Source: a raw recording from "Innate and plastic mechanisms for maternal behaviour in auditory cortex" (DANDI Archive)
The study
Pups away from the nest emit ultrasonic distress calls, and virgin females can learn to retrieve them while co-housed with a mother and litter. The authors image calcium in excitatory or inhibitory neurons of female auditory cortex during tones, recorded pup calls and tempo-morphed calls, to ask what is innate and what depends on experience and oxytocin.

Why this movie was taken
It is one of many recordings made at baseline, first retrieval and 24 h later. Mouse NV41 (C57BL/6), a co-housed virgin tested for retrieval every 12 h, is at the first-retrieval stage. Prototypical calls (most common interval between syllables) and non-prototypical calls were played; sound times are not stored. Two-photon imaging in vivo of a calcium indicator (type not recorded) in inhibitory neurons; cells brighten as calcium rises with firing. One grey panel, 0 to 58.11 s, 228 frames, from raw frames 180-413 of 1220 at about 3.9 frames per second. A 7-frame (1.8 s) running mean and smoothing blur fast changes; flickering grain is photon noise. Contrast is fixed; motion and bleaching are uncorrected. Scale not recorded; the picture may be rotated or mirrored. The excerpt was not chosen for its content and may be uneventful.

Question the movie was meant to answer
Do inhibitory neurons change brightness while prototypical and non-prototypical calls are played at this stage, and if so which cells and when?

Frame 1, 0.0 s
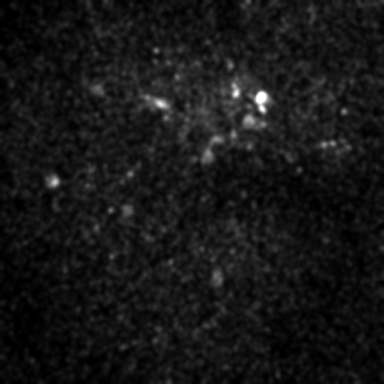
The tissue is auditory cortex of a living virgin female mouse, and the labelled cells are its inhibitory interneurons, a sparse minority among unlabelled excitatory neurons. When an interneuron fires, calcium enters through voltage-gated channels, the indicator brightens, and the signal decays as calcium is pumped out. In other work on auditory cortex, these cells release GABA onto excitatory neurons and shape their timing and selectivity, and pairing calls with oxytocin shifts the balance of inhibition and excitation. The experiment asks whether, at first retrieval, these cells respond to pup calls at prototypical and non-prototypical tempos.

At the start, perhaps a dozen structures stand clear of a dim background that is probably out-of-focus neurites. One compact, very bright body with a smaller bright spot against it dominates a loose cluster of dimmer cells; a spindle-shaped cell tapers into a process, and a dimmer soma carries a curved, dendrite-like extension. Away from the cluster lies a faint isolated soma with a small spot beside it, and beyond that a bright, round, distant cell. Beaded spots elsewhere are probably dendrites or axons crossing the plane.

One frame cannot separate firing from high resting calcium, strong indicator expression or, in the steadily brightest body, an unhealthy, calcium-loaded cell. This is therefore a baseline, and only later rises and decays will reveal activity.

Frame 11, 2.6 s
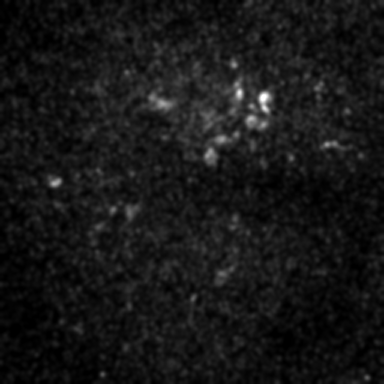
The brain is moving slightly under the microscope, and no interneuron shows a change that can be assigned to firing. Every landmark, from the distant round cell to the bright cluster, shifts the same way by a small fraction of a soma width, mostly after about 1.3 s.

Cell outlines change too, which suggests the focal plane is cutting the cells at a slightly different depth. The spindle-shaped cell loses its crisp, bright centre and becomes broader and dimmer. The soma with the curved process becomes a distinct oval, and the row of beads beyond the cluster joins into a thin, continuous neurite. A calcium rise would brighten a cell without reshaping it, and these gains and losses appear together across unrelated cells. Breathing, a postural shift or locomotion could each move the cortex this way.

A fall in calcium in the spindle cell or the very bright body, which also dims somewhat, remains possible but cannot be separated from this motion. No call response is established.

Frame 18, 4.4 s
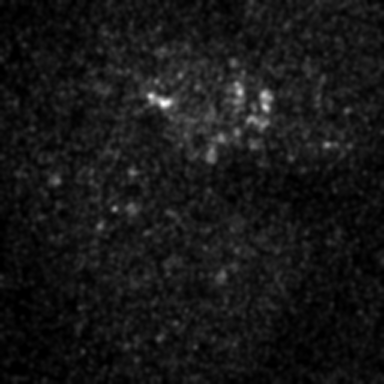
The distant round cell loses about half its brightness here, from 2.6 to 4.4 s, while staying in place and only slowly losing its round profile. Calcium clearance after earlier firing could do this, but the tissue is also moving in depth, so the fall cannot be assigned.

That movement shows in the other interneurons, which are being cut at a different level. The spindle-shaped cell, broad and dim at 2.6 s, sharpens into two bright lobes, mostly between 3.1 and 3.6 s, then brightens a little more by 4.4 s. Over the same period the thin neurite beyond the cluster breaks back into beads, and a rounded cell beside the very bright body becomes a curved band. Opposite gains and losses in unrelated cells, with altered outlines, fit tissue movement better than calcium. The neurite's return to beads and the spindle cell's return to a crisp profile strengthen the earlier reading that its dimming was motion.

The spindle cell's gain is the largest here, so a calcium rise could add to it. A later decay without reshaping would support firing; for now, no call response is established.

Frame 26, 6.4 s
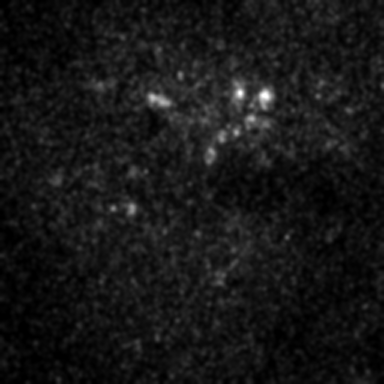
The plane through these interneurons seems to have shifted again, and the changes still look more like tissue movement than firing. The spindle cell loses its bright lobe from about 5.4 s and becomes an even, dimmer bar. It fades while changing shape, so it does not meet the test set earlier for a calcium decay.

Other cells gain as it fades. The very bright body goes from two stacked lobes to one compact, brighter mass, mostly between 5.6 and 6.4 s, and its neighbour condenses to a bright spot. The oval soma at the end of the curved process becomes a small ring, and the beads along that process sharpen while the neurite beyond the cluster fades. The ring probably means the plane now crosses the cell's middle, with indicator largely kept out of the nucleus.

The bright body's late rise is the best candidate for added calcium, but it also resembles a return to its compact starting profile. No call response is established.

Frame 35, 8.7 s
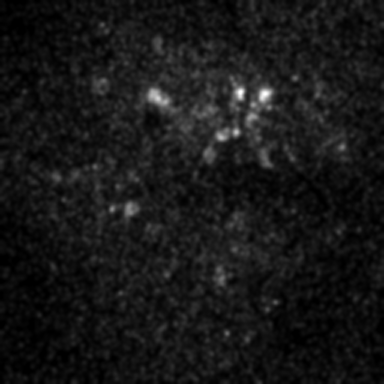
The imaged plane steps to a new depth between about 6.5 and 7.5 s, the largest change of view so far, and brings new parts of these interneurons into view, so this does not read as a call response. In that second the two beads nearest the cluster on the curved process brighten, and the larger swells into a rounded body. Meanwhile the oval soma at the process's end loses its ring and becomes a dimmer, filled patch, with a faint thin tail beyond it from about 7.7 s. This would fit the plane leaving the middle of that cell. The beaded neurite beyond the cluster is no longer seen.

Elsewhere a short, thick process emerges below the cluster, a faint ring-shaped soma appears beyond the spindle cell, and the isolated soma becomes fuller and rounder. The distant cell fades almost into the background. The spindle cell brightens again but also thickens.

The larger bead is now almost soma-sized, so it may be a separate small cell rather than part of a dendrite, as I had assumed. Its sustained gain is the best candidate for added calcium, though its changed outline, and its timing with everything else, leave motion more likely.

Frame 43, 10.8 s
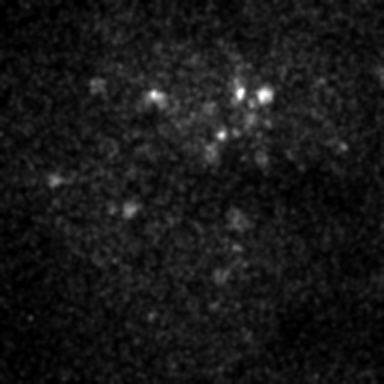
The plane through these interneurons is probably still moving in depth, so cell parts keep entering and leaving view and no firing can be assigned. The larger bead on the curved process shrinks from a rounded body to a compact, bright point by 10.5 s, while its smaller partner fades. Calcium clearance should dim a cell without shrinking its outline, so this weakens both my calcium reading of that bead and my suggestion that it is a separate small cell; a dendrite or its swelling crossing the plane fits at least as well.

Unrelated structures change over the same two seconds. The thick process below the cluster reduces to a faint rounded patch, the spindle cell's second lobe dims, and the ring-shaped soma beyond it fills in. The small spot beside the isolated soma fades while that soma holds steady.

The distant cell, which had almost vanished, returns from about 9 s to a moderate brightness by 10.8 s. Added calcium is possible, but its round profile also re-forms as it brightens and neighbouring beads fade, so refocusing is likelier.

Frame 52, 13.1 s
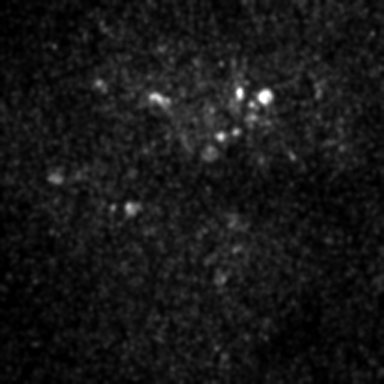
The plane through these interneurons stays near the level it reached at about 7 s and makes only smaller excursions, so the changes still look more like recutting than coordinated firing. Between about 11.8 and 13.1 s, the very bright body tightens into one round, brighter mass and its neighbour narrows to a compact spot. The soma at the end of the curved process rounds up, with a hint of a ring, and the spindle cell, briefly sharper near 11.5 s, stretches into a slender bar. The neurite seen beyond the cluster in the first seconds has not returned as its row of beads, as expected if this deeper or shallower level persists.

The smaller bead on the curved process brightens steadily from 11.8 s while its larger partner does not, making it the best calcium candidate here. However, nearby spots sharpen with it, while the patches below the cluster fade and a short neurite segment appears beyond it. The distant cell roughly holds its brightness but loses its compact shape, which supports refocusing as the cause of its earlier gain. No call response is established.

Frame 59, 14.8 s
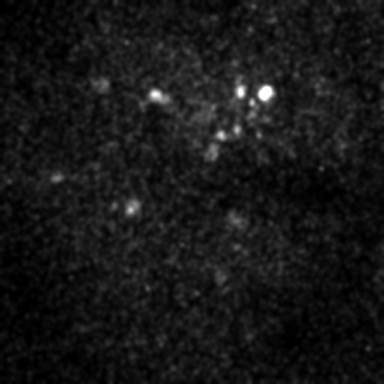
The imaged plane through these interneurons is probably still shifting slightly in depth, but the very bright body now gives a somewhat better calcium candidate than earlier ones. It brightens by about a fifth from about 13.4 s, then holds to 14.8 s, keeping its round outline while its immediate neighbour gains only about a tenth. A calcium rise could do this, as could the plane moving nearer its middle, which the neighbour's smaller gain allows; its core is too bright on this display to judge the size of the rise, and no decay has followed.

Motion explains the other cells better. The spindle cell shortens from a slender bar to a bright end with a dim tail, as a faint thin process appears at that end. The soma at the end of the curved process shows a ring near 13.8 s, then narrows. The soma beyond the spindle cell spreads from a spot into a dim disc, and the short neurite segment fades. The smaller bead rises only a little further, which does little for its candidacy. No call response is established.

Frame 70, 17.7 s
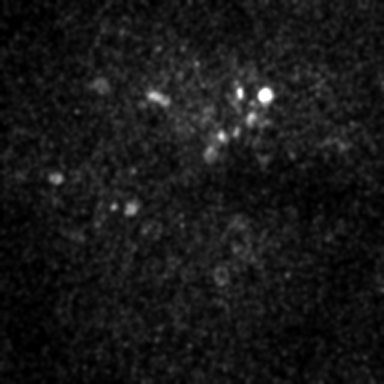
The plane through these interneurons has probably moved a little in depth again, now crossing the middles of several faint cells, so I still cannot assign firing. By 17.2 to 17.7 s, the patch well below the cluster opens into a small ring, and another faint ring appears near the isolated soma. A dark centre fits indicator kept out of the nucleus. Meanwhile the spindle cell loses its bright end and evens into a bar, as it did at 6.4 s.

Three gains could include calcium. The larger bead on the curved process brightens by about half from 14.6 s, peaks near 16.1 s and has lost about half of that gain by 17.7 s, while its smaller partner fades and narrows. An oval body between the very bright body and the beads brightens from 15.4 s to about 16.4 s and stays up. The distant cell brightens from 16.4 s, but it rounds up as the spot beside the isolated soma sharpens, so refocusing is likelier.

The very bright body stays bright with no visible decay almost three seconds on, which weakens its case as a brief response. No call response is established.

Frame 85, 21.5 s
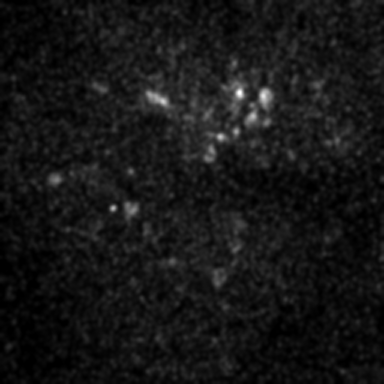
The very bright body finally dims, which could be calcium being cleared, but its outline changes as it fades, so the plane moving off its middle is at least as likely. It starts to lose brightness after about 18.4 s, falls mostly between 18.9 and 20.2 s, then stays dimmer to 21.5 s, while its immediate neighbour stays bright. A fall over one to two seconds is plausible for calcium clearance, although the running mean stretches it. However, the round body becomes an uneven oval with a tapered end, recalling its less compact profile before 6.4 s.

Unrelated cells are recut over the same period. The cell beyond the spindle cell narrows from a disc to a short bar, the isolated soma becomes lobed, and the soma at the end of the curved process opens into a ring by 21.0 s. The oval body between the bright body and the beads dims, then recovers from 20.2 s, so its earlier gain was not a steady rise. No call response is established.

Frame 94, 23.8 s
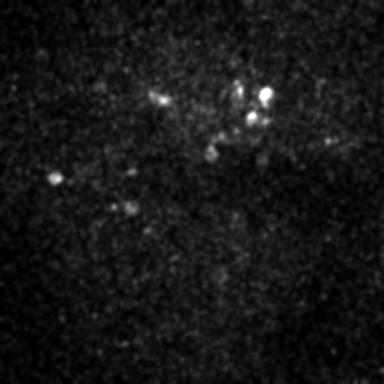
Three interneurons now brighten within about two seconds, so a shared calcium rise is worth considering although the plane is also moving in depth. The very bright body regains its brightness between about 21.7 and 22.8 s, and the oval body between it and the beads climbs from about 20 s with its steepest rise near 22.5 s. The distant cell follows, starting near 22.3 s and still rising at 23.8 s, when it is about twice its level at 22 s. Common input could recruit such separated cells, though their onsets differ.

The distant cell is the strongest candidate: it brightens in place and keeps nearly the same round outline, while the spot beside the isolated soma fades. The very bright body also brightens early in its recovery without much change of outline, so calcium may contribute to its fall and return.

However, the oval body condenses into a round mass, the bright body's immediate neighbour dims and lengthens, the larger bead fades, the cell beyond the spindle cell nearly vanishes, and the low patch loses its definition. The beaded neurite beyond the cluster also returns, so the plane has changed level and some of these gains are probably refocusing. No call response is established.

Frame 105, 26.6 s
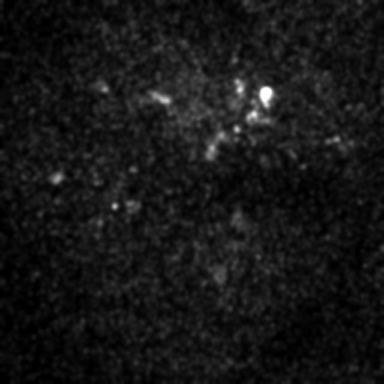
The distant cell beyond the isolated soma now completes a rise and fall that is probably a calcium transient, and therefore firing. It keeps brightening to a peak near 24.6 s, more than twice its level at 22 s, loses about half the gain by 26.1 s and is close to its earlier level by 26.6 s. A fall over about two seconds suits calcium clearance, and the cell keeps its place and nearly its full outline throughout, becoming only slightly less round at the end. Its near neighbours show no matching swing: the isolated soma drifts steadily dimmer and the spot beside it rises only modestly.

The shared rise suggested at 23.8 s weakens, because the three cells part company. The very bright body stays bright, while the oval body next to it fades gradually from about 24 s and becomes an irregular patch.

Unrelated cells are recut meanwhile: the spindle cell thins to a slender bar, the cell beyond it reappears from about 25.1 s, and the soma on the curved process narrows into a band continuous with that process as the bead nearest the cluster sharpens. Refocusing therefore still explains most other changes. The sound times are unknown, so no call response is established.

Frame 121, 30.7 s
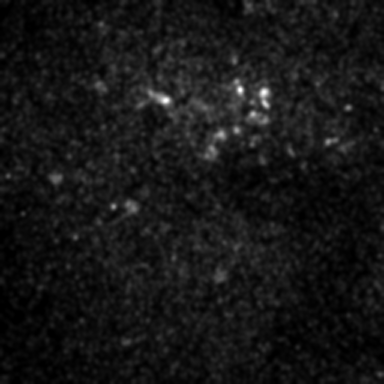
The distant cell returns to a dim resting level by about 28 s and then levels off in place, which completes its probable calcium transient about six seconds after it began. It settles somewhat below its level before the rise and its disc is less sharp, so motion may add to the last part of the fall.

The plane through the other interneurons has probably moved again, to a level resembling the first seconds, because the very bright body splits into two stacked lobes while the spindle cell regains a bright end. The bright body narrows mainly between 27.9 and 28.7 s and keeps losing area to 30.7 s, so its dimming looks more like a new cut than calcium clearance.

The spindle cell's bright end appears by 28.7 s and persists, but at its other end two thin branches, probably dendrites, come into view by 30.7 s, again favouring refocusing. The isolated soma fills out to about 29.4 s, then becomes irregular with a faint process trailing from it. The oval body brightens again to about 28.2 s, then loses more than half its signal and becomes a dim, broken outline; calcium could contribute, but its changed shape leaves motion open. No call response is established.

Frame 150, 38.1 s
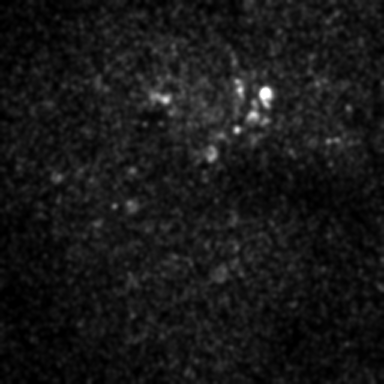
The plane through these interneurons probably drifts slowly in depth, then recuts the cluster more quickly after about 35.6 s. The very bright body stays two-lobed until then. Its upper lobe brightens and swells into a round mass by 36.9 s and more by 38.1 s, overtaking the lower lobe, which stays in view.

A calcium rise could contribute, but the oval body also condenses and brightens, and the soma on the curved process opens into a ring, suggesting a cut through its middle with the nucleus excluded. The bead nearest the cluster stays compact and brightens by about two fifths after 37 s while its partner fades. The neurite beyond the cluster remains beaded, so the plane has not gone back to the level held from about 7 to 19 s, when that neurite was out of view.

The spindle cell dims gradually from about 32.0 s, loses its branches and ends as a short, irregular body, so this is not clean calcium decay. The isolated soma dims by 35.6 s and recovers by 36.9 s. The distant cell shows no clear second transient. No call response is established.

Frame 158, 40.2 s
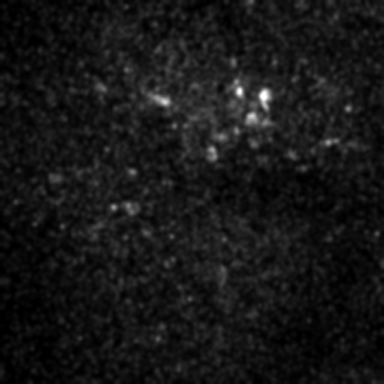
The plane through these interneurons has probably moved in depth again, mostly after about 38.9 s, so the changes still fit recutting better than firing. The spindle cell turns from a short, irregular body into a slender, tapered bar by 39.9 s. The isolated soma develops a darker centre, the low patch narrows to a faint streak, and the neurite beyond the cluster becomes more continuous.

The very bright body's upper lobe shrinks into a teardrop with a tapered tail, while its immediate neighbour condenses to a bright spot. This loss of outline weakens calcium as the cause of the lobe's earlier swelling.

The bead nearest the cluster is the best candidate for a calcium fall: having brightened just before 38.1 s, it fades in place to about half by 40.2 s while its partner holds. That rise and fall would suit a small transient, but a dendritic swelling could as easily enter and leave the plane. The soma on that process keeps its ring but narrows. No call response is established.

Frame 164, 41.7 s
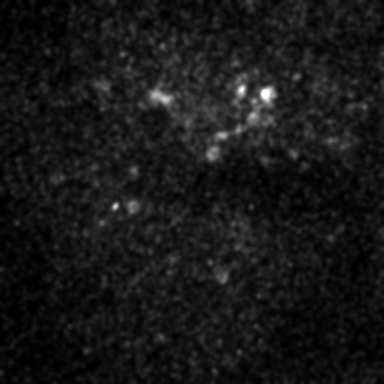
The plane through these interneurons has probably shifted in depth again, mostly between 40.4 and 41.2 s, exposing more of some cells without a clear firing response. The spindle cell broadens from a slender bar into a two-lobed body with a short projection. The very bright body loses its tapered tail and becomes compact and round, while the oval body next to it dims and narrows. The low patch rounds up again as the neurite beyond the cluster fades, another mixture that favours recutting.

The beads on the curved process sharpen and join into a nearly continuous strand between the soma, which becomes rounder, and the oval body. This supports a beaded dendrite over separate small cells, although the strand could merely overlap the oval body.

The spot beside the isolated soma is the best calcium candidate: it brightens steadily from about 40.7 s and stays compact while that soma shows no matching gain. A small process coming into focus would look similar, and no decay has followed. No call response is established.

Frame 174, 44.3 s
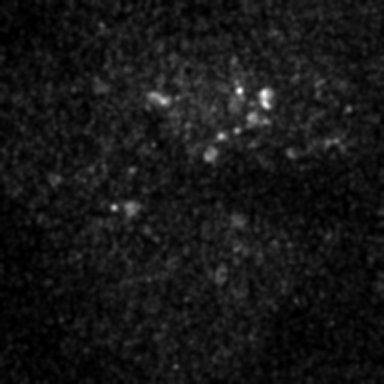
The plane through these interneurons has probably shifted in depth again, mainly between 42.5 and 43.5 s, because several cells change outline together. The very bright body grows a second lobe from about 43.0 s and becomes comma-shaped, while its immediate neighbour contracts to a compact spot with a dim, soma-sized patch beside it. The spindle cell narrows, losing its short projection. Beyond the cluster, the beaded neurite returns from 43.5 s, and a faint new patch appears between the cluster and the low patch, which opens into a narrow ring.

The spot beside the isolated soma now begins the fall its earlier rise lacked: it stays bright to about 43.8 s, then dims by about a quarter to 44.3 s. Calcium clearance is possible, but the spot also changes from a tilted oval to a round point as the soma broadens and gains some brightness itself, so refocusing remains likelier.

The strand on the curved process separates into beads that keep their alignment, which is compatible with a beaded dendrite partly leaving the plane. No call response is established.

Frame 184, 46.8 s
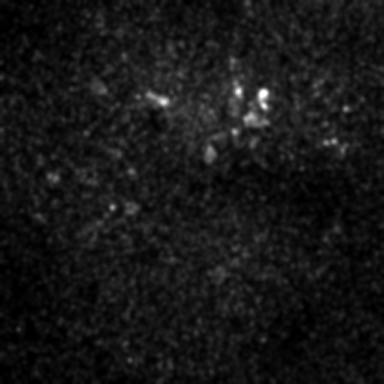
The plane through these interneurons has probably drifted in depth again, mostly between about 45.1 and 46.1 s, and this explains the changes better than firing does. On the curved process, the bead nearest the soma fades from 45.1 s and leaves a faint, thin streak by 46.8 s, while the bead nearest the cluster persists. Over the same period the soma loses its darker centre and becomes a filled teardrop tapering toward that streak. This suggests the cut has left the nucleus and is passing through cytoplasm near the base of a dendrite.

Other cells are recut too: the oval body merges with its small neighbour into a broad patch, the low patch loses its ring, and the faint patch above it disappears.

The spot beside the isolated soma keeps dimming while staying round, extending its possible calcium decay. However, the soma dims alongside it, so a shared loss of focus is at least as likely. No call response is established.

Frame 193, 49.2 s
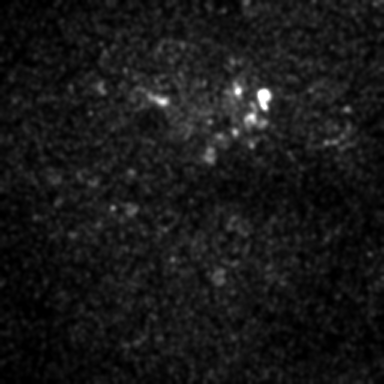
The plane through these interneurons has probably shifted in depth again, mostly between about 47.6 and 48.4 s, and recutting still explains more than firing does. On the curved process, the faint streak thickens into a wedge by 47.6 s and becomes a rounded bead by 48.1 s, restoring the aligned row between soma and cluster, as expected if a beaded dendrite re-enters the plane. The soma then loses its teardrop taper and looks pinched by 49.2 s. The oval body contracts to a bright spot with a short process, the low patch fills out into a rounded disc, and the neurite beyond the cluster joins into a curved line.

The very bright body's upper lobe brightens from about 47 s, by roughly half to 49.2 s, and merges on the display with the lower one, which also gains. Added calcium is possible, and the lobe's clipped brightness exaggerates its swelling, but its neighbour brightens too up to 48.4 s, so motion remains at least as likely.

The spot beside the isolated soma dims further while that soma now roughly holds, slightly strengthening its possible calcium decay. No call response is established.

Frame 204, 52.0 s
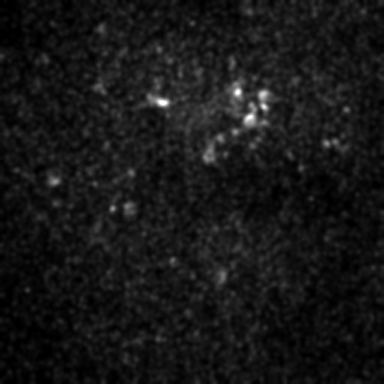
The very bright body fades to less than half, but it also separates into pieces, so the plane leaving its bright core is likelier than calcium clearance. It shrinks from about 50.2 s and continues to 52.0 s, leaving a dim upper patch and a smaller lower spot with a gap between them. It was about as dim near 5 s and 35 s, so this is a recurring state. The gap suggests its two lobes may be separate structures, or parts of one cell joined out of plane.

Other cells are recut meanwhile. The spindle cell shortens to a bright end, the low patch narrows to a streak, and the neurite beyond the cluster breaks into beads by 50.9 s. The bead nearest the cluster dims, while the soma on the curved process fills out and stretches toward its neighbouring bead.

The oval body is the best calcium candidate: it dims to about 51.2 s, then brightens sharply to 52.0 s while the very bright body next to it is still dim. The distant cell brightens modestly from about 50.2 s and stays up, far less than at 24.6 s, and becomes more compact as the isolated soma rounds up, so refocusing is plausible there. No call response is established.

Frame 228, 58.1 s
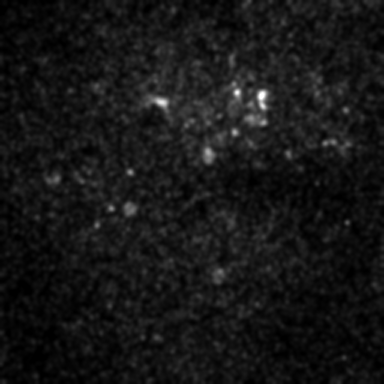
The oval body beside the very bright body now gives a rise and fall that is probably a calcium transient. It brightens to a peak near 53.2 s, more than twice its level two seconds before, then falls steadily, with half the gain gone by about 56 s and most of it by 57.4 s. It keeps much the same outline to about 55.6 s, as expected for calcium clearance; afterwards it breaks into a dim, irregular patch, so recutting probably adds to the end of the fall.

The plane keeps moving in depth. The very bright body recovers between 52.0 and 54.0 s, growing round as its two parts rejoin, then narrows by 58.1 s, so its deep fade was reversible and its lobes are more likely linked than the gap at 52.0 s suggested. The bead nearest the cluster sharpens late on while the other bead blurs, and the low patch rounds up. The soma on the curved process brightens by about two fifths from 52.5 s to 55.0 s and then dims, a weaker calcium candidate because it also fills out.

The distant cell dims by 54.0 s, partly recovers, then ends as a crescent. Without sound times or motion correction, this excerpt cannot show whether any interneuron responds to either call type.

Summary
Inhibitory interneurons in the female's auditory cortex brighten when firing admits calcium and dim as calcium is cleared. In other work they release GABA onto excitatory neurons and shape responses to sound. Here, brain movement dominates most changes: sparse cells repeatedly change outline together as the plane cuts them at different depths. Landmarks shift sideways by about a quarter of a soma width, mostly in the first 7 s, then wander by less. The plane steps to a new depth near 7 s, holds there to about 19 s with the neurite beyond the cluster out of view, then leaves by about 22 s.

Two cells stand out from this motion. The distant cell beyond the isolated soma, bright at 0.0 s and faded by 8 s, rises from about 22.3 s to a peak near 24.6 s, more than doubling, and is dim by 28 s, in place and with little change of outline. The oval body more than doubles from 51.2 s to 53.2 s and falls by 57.4 s. In awake mice, somata change brightness relatively little with axial shifts of a few microns (PMC7318612), which supports calcium in both. The very bright body repeatedly fades and recovers, with lows near 5, 20, 35 and 52 s. The beads beside the cluster align into a strand at 41.7 s, probably a dendrite.

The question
In part. At least two interneurons probably fire: the distant cell at 22.3 to 28 s and the oval body at 51.2 to 57.4 s. At moments when the rest of the view looks most similar, each is clearly dimmer. Weaker candidates are the spot beside the isolated soma, which brightens from 40.7 s, peaks by 43.8 s and then dims, the larger bead at 16.1 s, and the very bright body. Without sound times, none of these can be assigned to prototypical or non-prototypical calls, or separated from spontaneous firing. This does not show that the other interneurons are silent or unresponsive.

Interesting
1. The distant cell is probably an intermittently active interneuron. In another recording of the same field from this mouse at this stage, with prototypical calls, it is several times brighter in the first 10 s than after 16 s. Local tilt could still contribute. Confidence is moderate to high for firing at 24.6 s, moderate for the early fade. Test: align its transients to sound times, with a calcium-independent second label.

2. The curved process repeatedly appears as aligned beads, joined at 41.7 s. It may be a beaded dendrite, a form common in interneurons, or an undulating process crossing the plane. Confidence is moderate for one process, low for true beading. Test: take a high-resolution depth stack.

3. The very bright body dominates much of the movie, possibly from strong indicator expression, high resting calcium or poor health, yet it swings by about twofold or more, so some of its brightness may be activity. Confidence is moderate that it is unusual, low on the cause. Test: look for indicator in its nucleus, measure calcium by lifetime imaging with a suitable indicator, and re-image days later.

